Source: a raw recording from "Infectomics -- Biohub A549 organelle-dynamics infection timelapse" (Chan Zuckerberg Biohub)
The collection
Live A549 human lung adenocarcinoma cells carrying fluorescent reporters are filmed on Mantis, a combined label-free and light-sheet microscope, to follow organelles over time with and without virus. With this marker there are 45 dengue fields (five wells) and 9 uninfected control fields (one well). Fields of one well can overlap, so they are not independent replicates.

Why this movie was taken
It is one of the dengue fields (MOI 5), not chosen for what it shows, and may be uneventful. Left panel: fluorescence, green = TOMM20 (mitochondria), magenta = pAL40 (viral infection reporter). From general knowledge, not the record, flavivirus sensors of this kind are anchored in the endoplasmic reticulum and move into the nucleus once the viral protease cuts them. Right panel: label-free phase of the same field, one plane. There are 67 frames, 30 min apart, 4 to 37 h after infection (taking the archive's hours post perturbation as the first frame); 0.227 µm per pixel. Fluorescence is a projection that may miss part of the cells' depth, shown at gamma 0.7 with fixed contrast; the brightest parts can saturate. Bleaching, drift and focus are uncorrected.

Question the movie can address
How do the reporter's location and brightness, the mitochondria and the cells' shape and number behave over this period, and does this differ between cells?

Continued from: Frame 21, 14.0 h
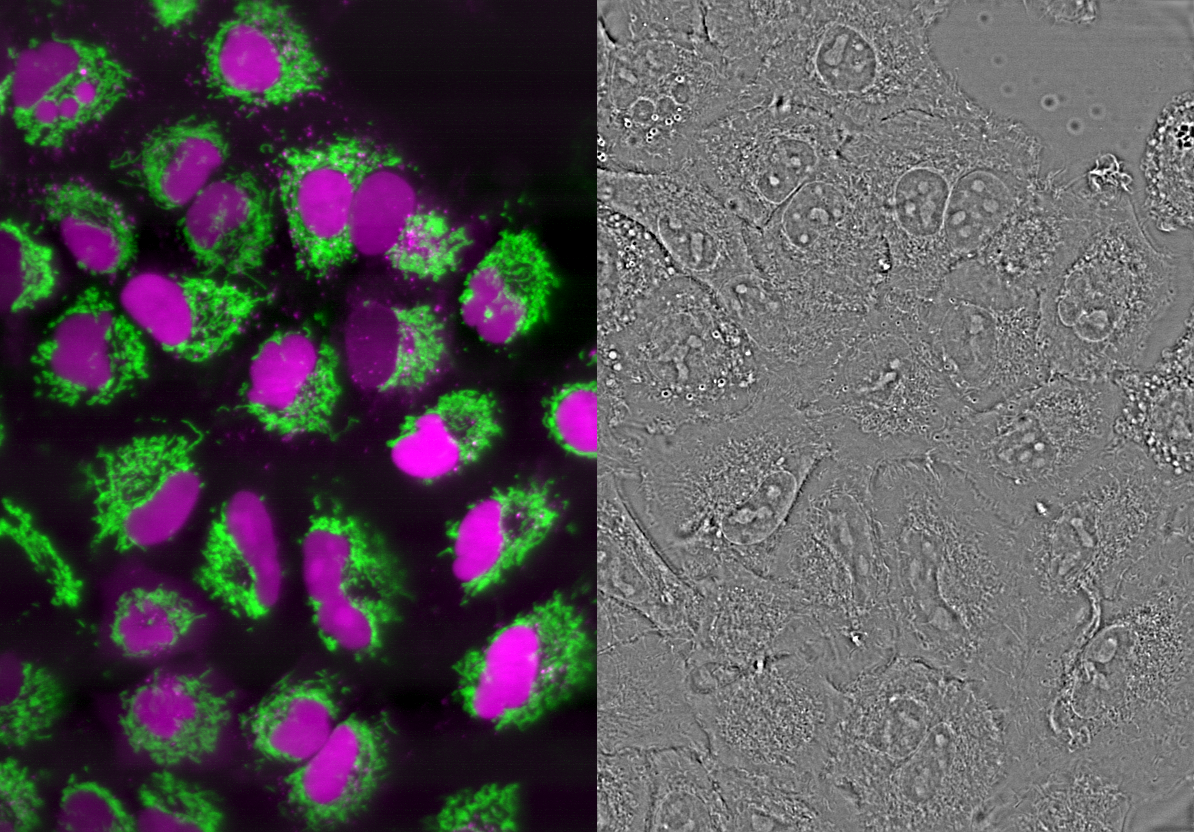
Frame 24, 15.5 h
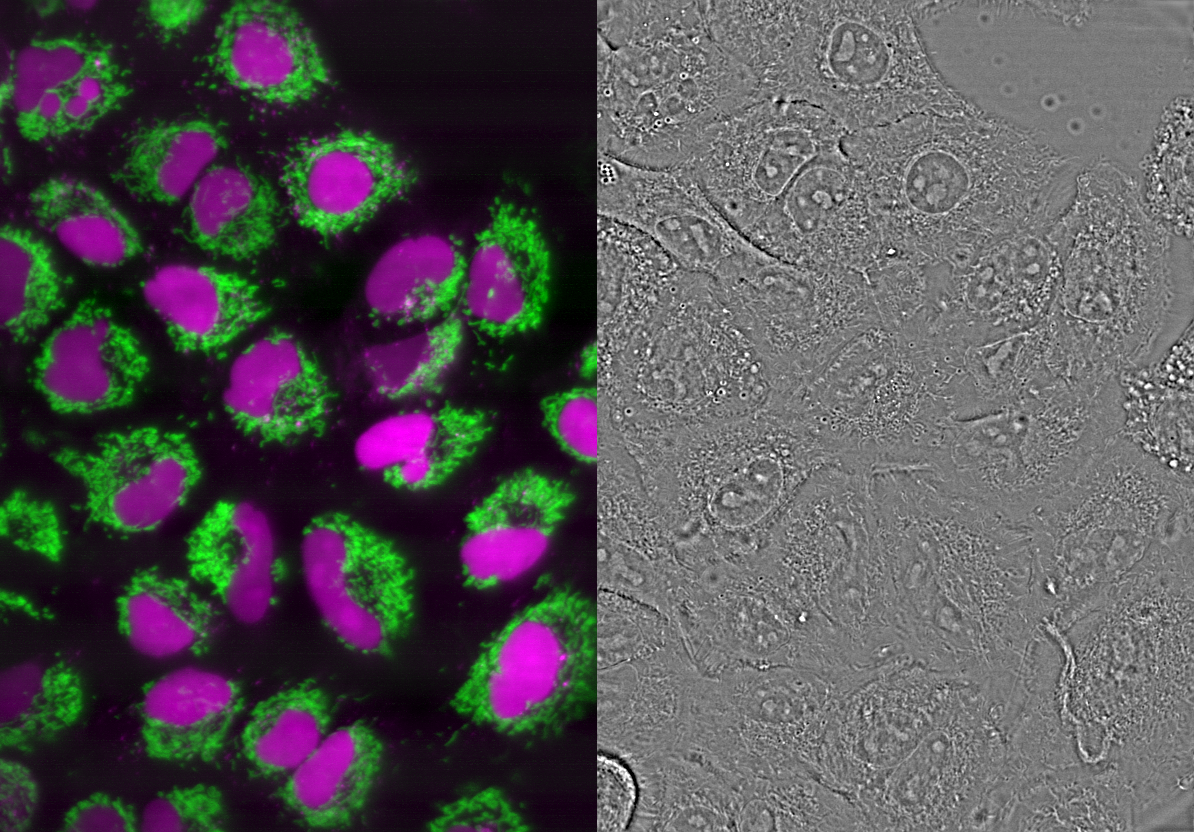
The lower-left A549 daughters finish rebuilding their nuclear pAL40 pool: the haze around their nuclei at 14.0 h clears, mostly by 14.5 h, while nuclear signal strengthens and evens out through 15.5 h. This again fits post-mitotic re-import, so their brightening is not evidence of NS2B-NS3 cleavage.

Elsewhere the cells migrate and reshape their nuclei. The touching pair in the upper centre separates, and the dimmer partner moves away as its mitochondria and pAL40 puncta come to overlap its nucleus. The lower-central nucleus loses its waist and becomes one smooth, curved body around the mitochondria, so its two-lobed shape was reversible and needs no nuclear breakup. One bright daughter from the 13.0 h division instead develops a deep cleft facing its mitochondria, probably through cytoskeletal or centrosomal forces.

The dim neighbour remains dim, and TOMM20 threads persist. A rounded cell appears at the lower-left edge by 15.5 h; it could be entering mitosis or detaching.

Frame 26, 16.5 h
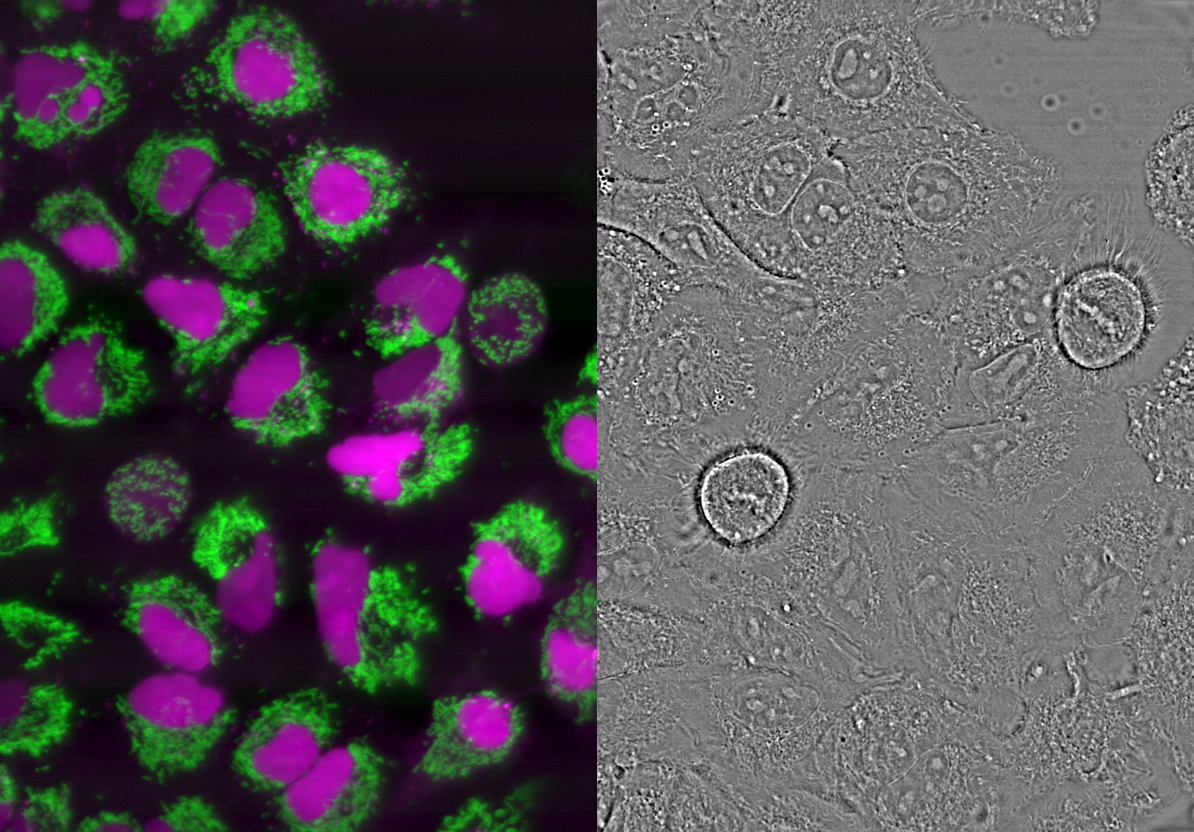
The A549 cells enter a burst of mitosis, including one with very strong nuclear pAL40. That lower-right cell, flat at 15.5 h, contracts into a teardrop on retraction fibres by 16.0 h, with fragmented mitochondria and pAL40 dispersed through its cytoplasm. By 16.5 h it has two daughters with bright nuclei, again fitting rapid re-import of an inherited pool rather than new NS2B-NS3 cleavage. Two more cells, one beside the open area and one left of centre, are round at 16.5 h, with scattered mitochondria and no pAL40-filled nucleus. The first shows a dense central bar, probably a metaphase plate. The rounded lower-left edge cell is replaced by spread cells, so division is likelier than detachment.

Both bright daughters from the 13.0 h division now have indented nuclei facing mitochondria-ringed clearings, probably centrosomal regions. This supports cytoskeletal or centrosomal deformation, though a mitotic error remains possible. TOMM20 networks persist in interphase cells. Nuclear pAL40 has levelled off, but it now outshines a depleted cytoplasm in nearly every interphase cell, so the shift looks largely complete.

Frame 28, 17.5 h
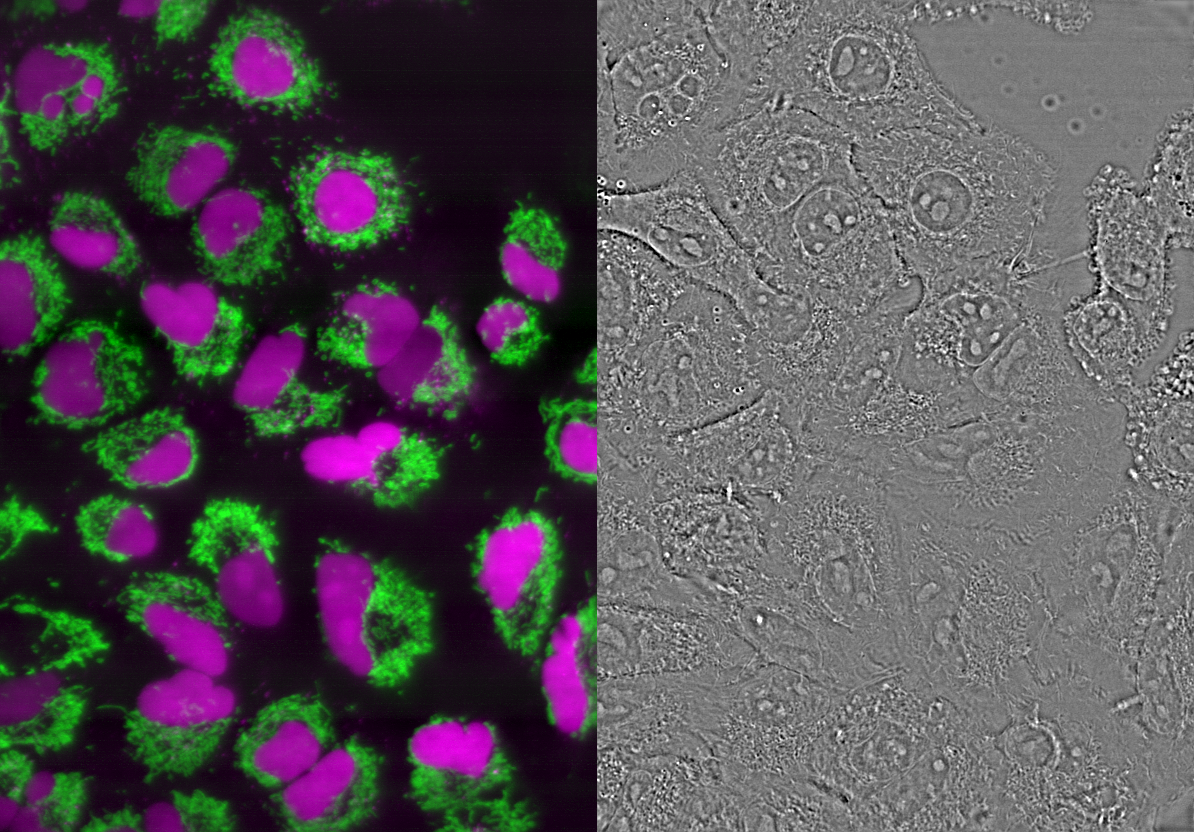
Both A549 cells that were rounded at 16.5 h complete mitosis, which supports reading the dense bar beside the open area as a metaphase plate. By 17.0 h each has given two daughters, with short mitochondria shared between them and pAL40 already returning to their nuclei. By 17.5 h the daughters have spread, their nuclei are brighter, and mitochondria are gathering on one side. This again fits re-import of an inherited pool. The very bright lower-right daughters also enlarge and brighten after division, so their gain is not independent evidence of NS2B-NS3 cleavage.

One indented nucleus from the 13.0 h division becomes a smooth oval, while its presumed sister keeps a lobed nucleus whose lower lobe recedes as an upper one bulges. This reversibility favours cytoskeletal deformation. The upper-left cell differs: small rounded bodies beside its main nucleus retain pAL40, perhaps nuclear lobes or micronuclei from mis-segregation.

Interphase cells keep their TOMM20 networks and show no general pAL40 rise.

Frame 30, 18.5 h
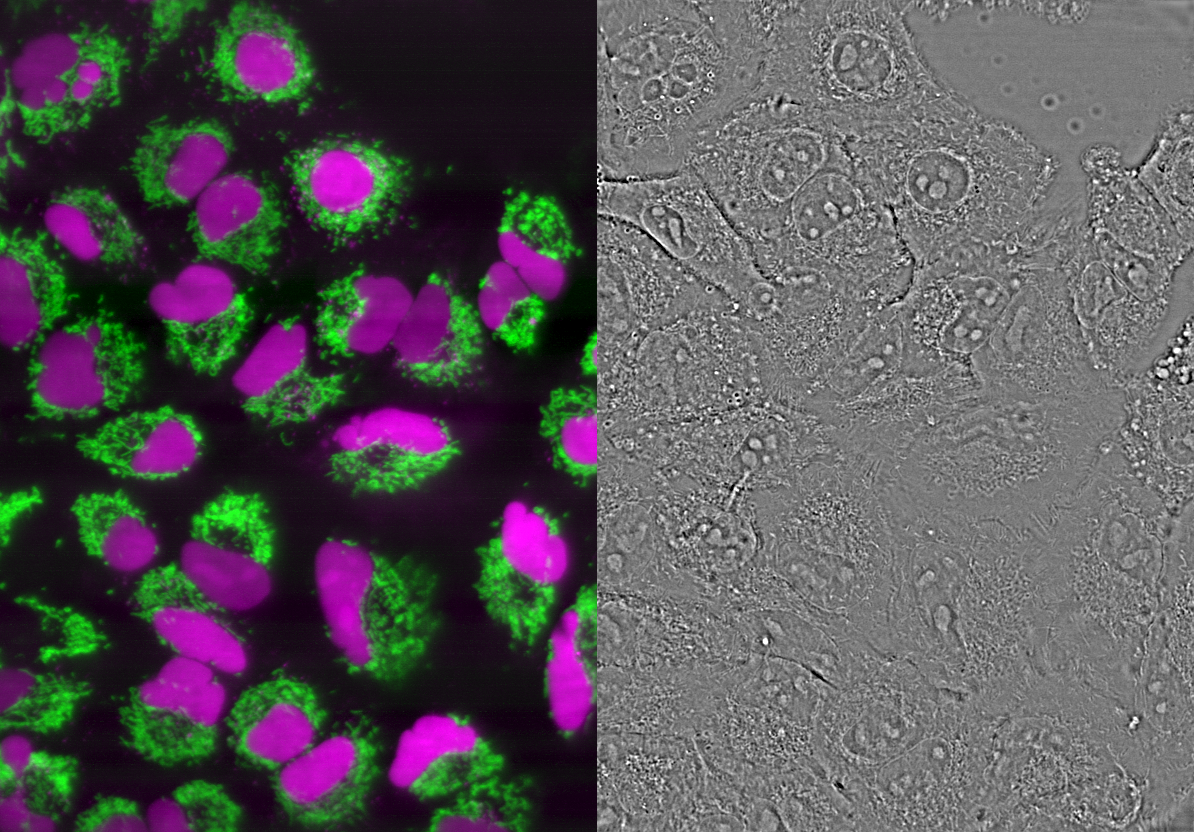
No new division is evident in this hour, and the A549 cells mainly reshape and reposition their nuclei. In the very bright cell right of centre, the nucleus shifts over its mitochondria: its large left lobe shrinks as the opposite side grows. By 18.5 h it caps the mitochondrial mass, with only small lobules trailing. Its presumed sister stays nearly smooth at 18.0 h, then becomes lobed again by 18.5 h. Repeated reversals in intact, pAL40-filled nuclei favour cytoskeletal pulling or pushing, perhaps with a soft lamina, over progressive nuclear breakup. At the lower-left edge, two pAL40-filled bodies are joined by a narrow neck, perhaps a lobed nucleus or a bridge left from the recent division.

Beside the open area, the recent daughters spread while their nuclei elongate and come to lie against each other, with mitochondria on opposite, outward sides, probably as they repolarise. The upper-left cell keeps its small rounded bodies, outlined in phase and holding pAL40, so they look like lasting micronuclei or lobes with functional envelopes.

Nuclear pAL40 stays on its plateau, far above the cytoplasm in nearly all cells. A flat signal at this stage fits a reporter already largely cut, and says little about whether protease is still active. TOMM20 networks persist.

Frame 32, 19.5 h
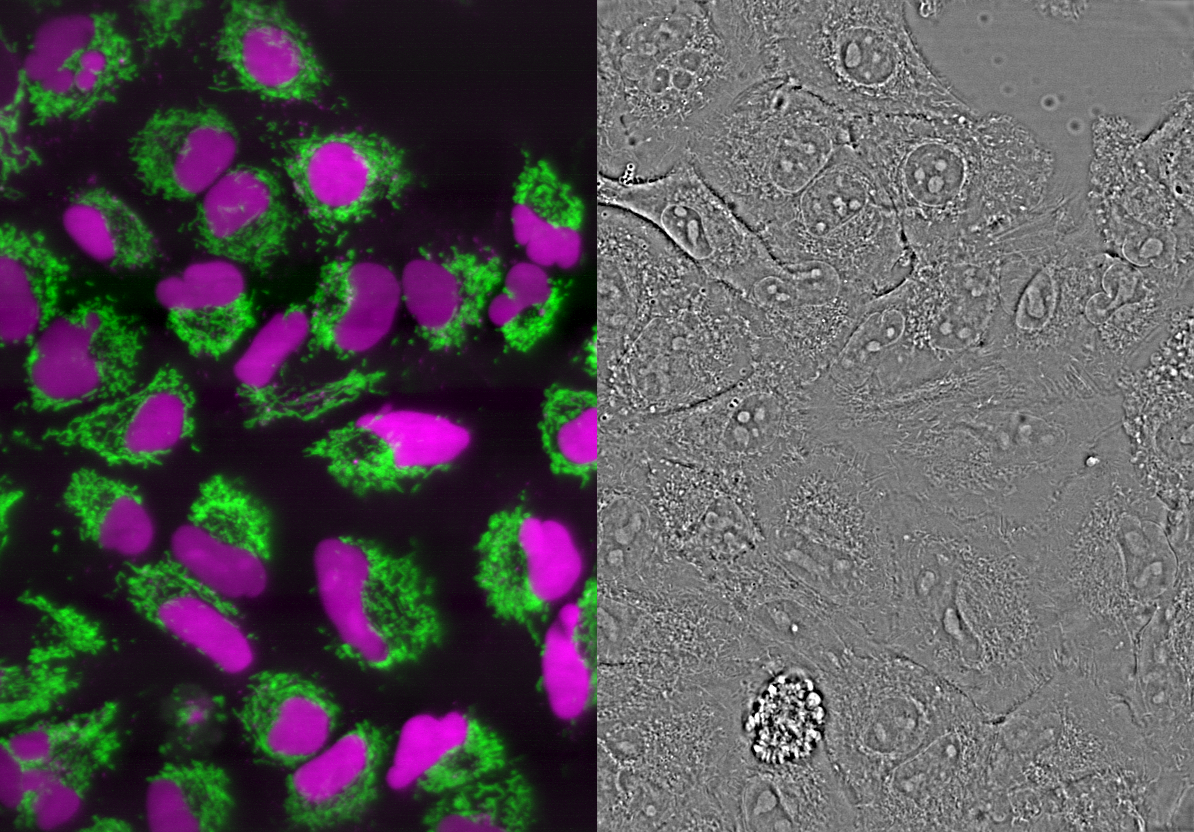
One A549 cell dies quickly, probably by apoptosis, the first clear death in this field. This lower-left cell is flat at 18.5 h, with a notched, pAL40-filled nucleus and threaded mitochondria. By 19.0 h it has contracted into a cluster of blebs, with a small TOMM20 clump and separate rounded pAL40 fragments. By 19.5 h the blebbed mass is more compact and both reporters are faint. In other cells, caspases activate actomyosin to drive such blebbing and help dismantle the nucleus. Leakage or degradation could explain the dimming, as could the rounded cell lying partly outside the imaged depth. Its touching neighbour stays spread and networked. The dying cell's pAL40 was already nuclear, like that of nearly all its neighbours, and did not jump before death. The reporter therefore fits infection but does not single this cell out, and dengue, a division defect or spontaneous death all remain possible.

The open-area daughters' nuclei move apart and become lobed. Left of centre, one cell stretches its mitochondria into long parallel threads alongside fibres visible in phase, probably aligning with its cytoskeleton. Survivors' nuclear pAL40 stays on its plateau.

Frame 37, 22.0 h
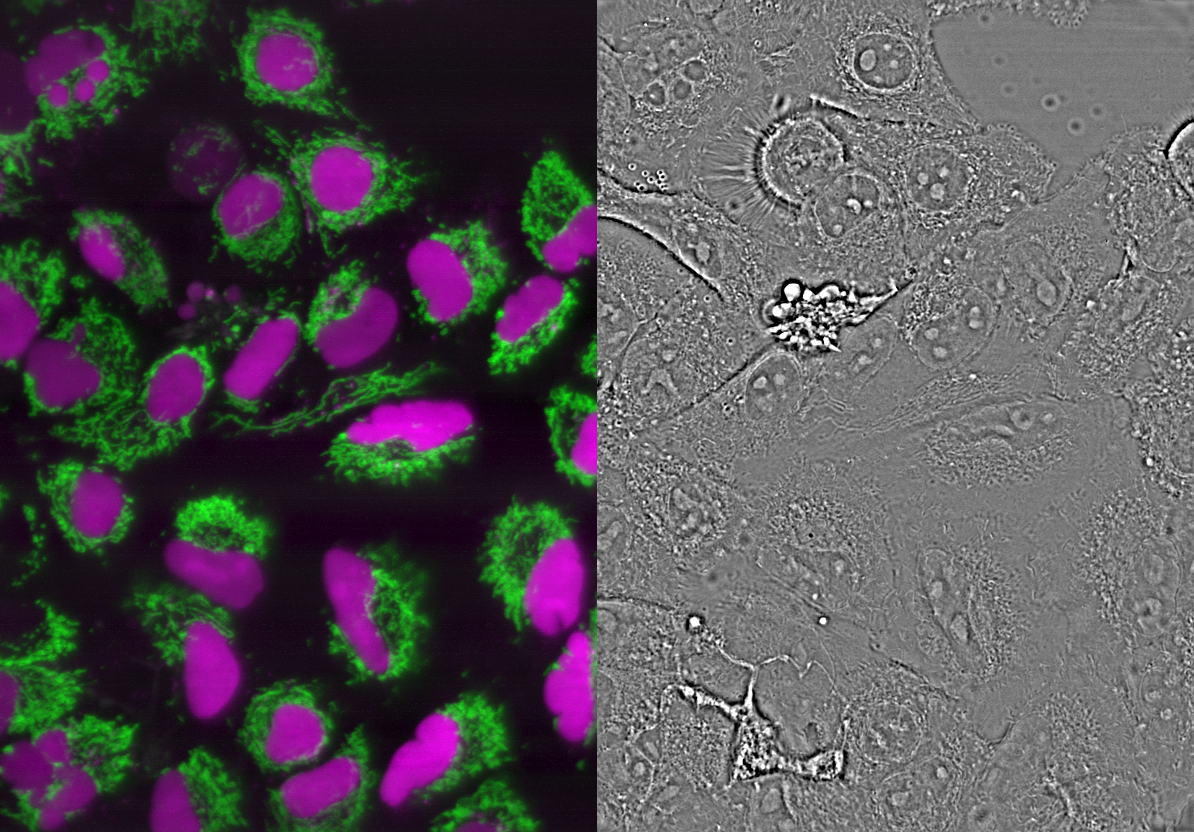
A second A549 cell dies, again probably by apoptosis. This cell, left of centre, is still flat with a lobed, pAL40-filled nucleus at 20.5 h. By 21.0 h it has contracted onto retraction fibres, with a smaller, rounder nucleus beside compacted mitochondria. By 21.5 h it is a cluster of blebs holding separate pAL40 bodies and TOMM20 debris. Its pAL40 had become nuclear hours earlier, and nothing further changes just before death. Its neighbours carry the same shift and stay networked, so the sensor marks these cells alike without predicting which dies.

The first dead cell's blebs extend into beaded, branching processes from 20.5 h, resembling apoptopodia, the protrusions that help apoptotic cells fragment.

The dimmer upper-centre cell rounds smoothly on retraction fibres by 22.0 h, its pAL40 dim and dispersed, so it is probably entering mitosis, although early death remains possible.

The stretched mitochondria lengthen further, and the lobed nucleus near the right edge becomes oval, again reversibly. Survivors' nuclear pAL40 shows little further change.

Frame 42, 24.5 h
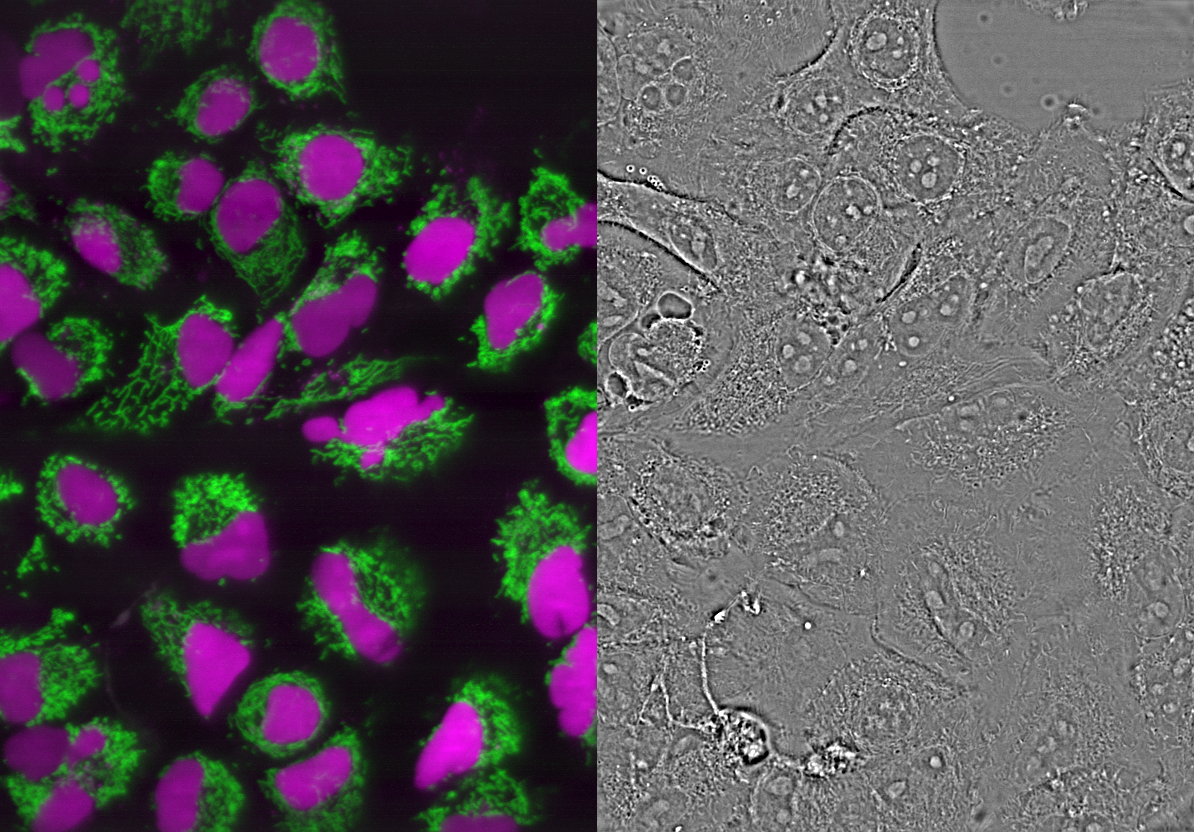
The rounded upper-centre A549 cell completes mitosis: by 22.5 h it has two daughters with mitochondria around small nuclei, and nuclear pAL40 strengthens through 23.0 h as they spread, again consistent with re-import.

A bright lower-right cell may briefly rupture its nuclear envelope. At 23.0 h its nucleus dims amid a cytoplasmic pAL40 haze, yet by 23.5 h the signal is nuclear again, without rounding or division. In other cells, nuclear-targeted proteins leak out and return this way after envelope repair, but this rests on one frame. The very bright central nucleus smooths by 23.5 h, then pushes out lobules, including a nearly separate body at 24.5 h, perhaps where its lamina is weak.

A left-edge cell develops large vacuoles by 23.0 h that persist, while its mitochondria condense beside its nucleus. Macropinocytosis or virus-induced vacuolation could explain this; its pAL40 does not clearly rise.

The second dead cell shrinks to scattered debris, either engulfed by neighbours or shed, and the first gathers into compact clusters.

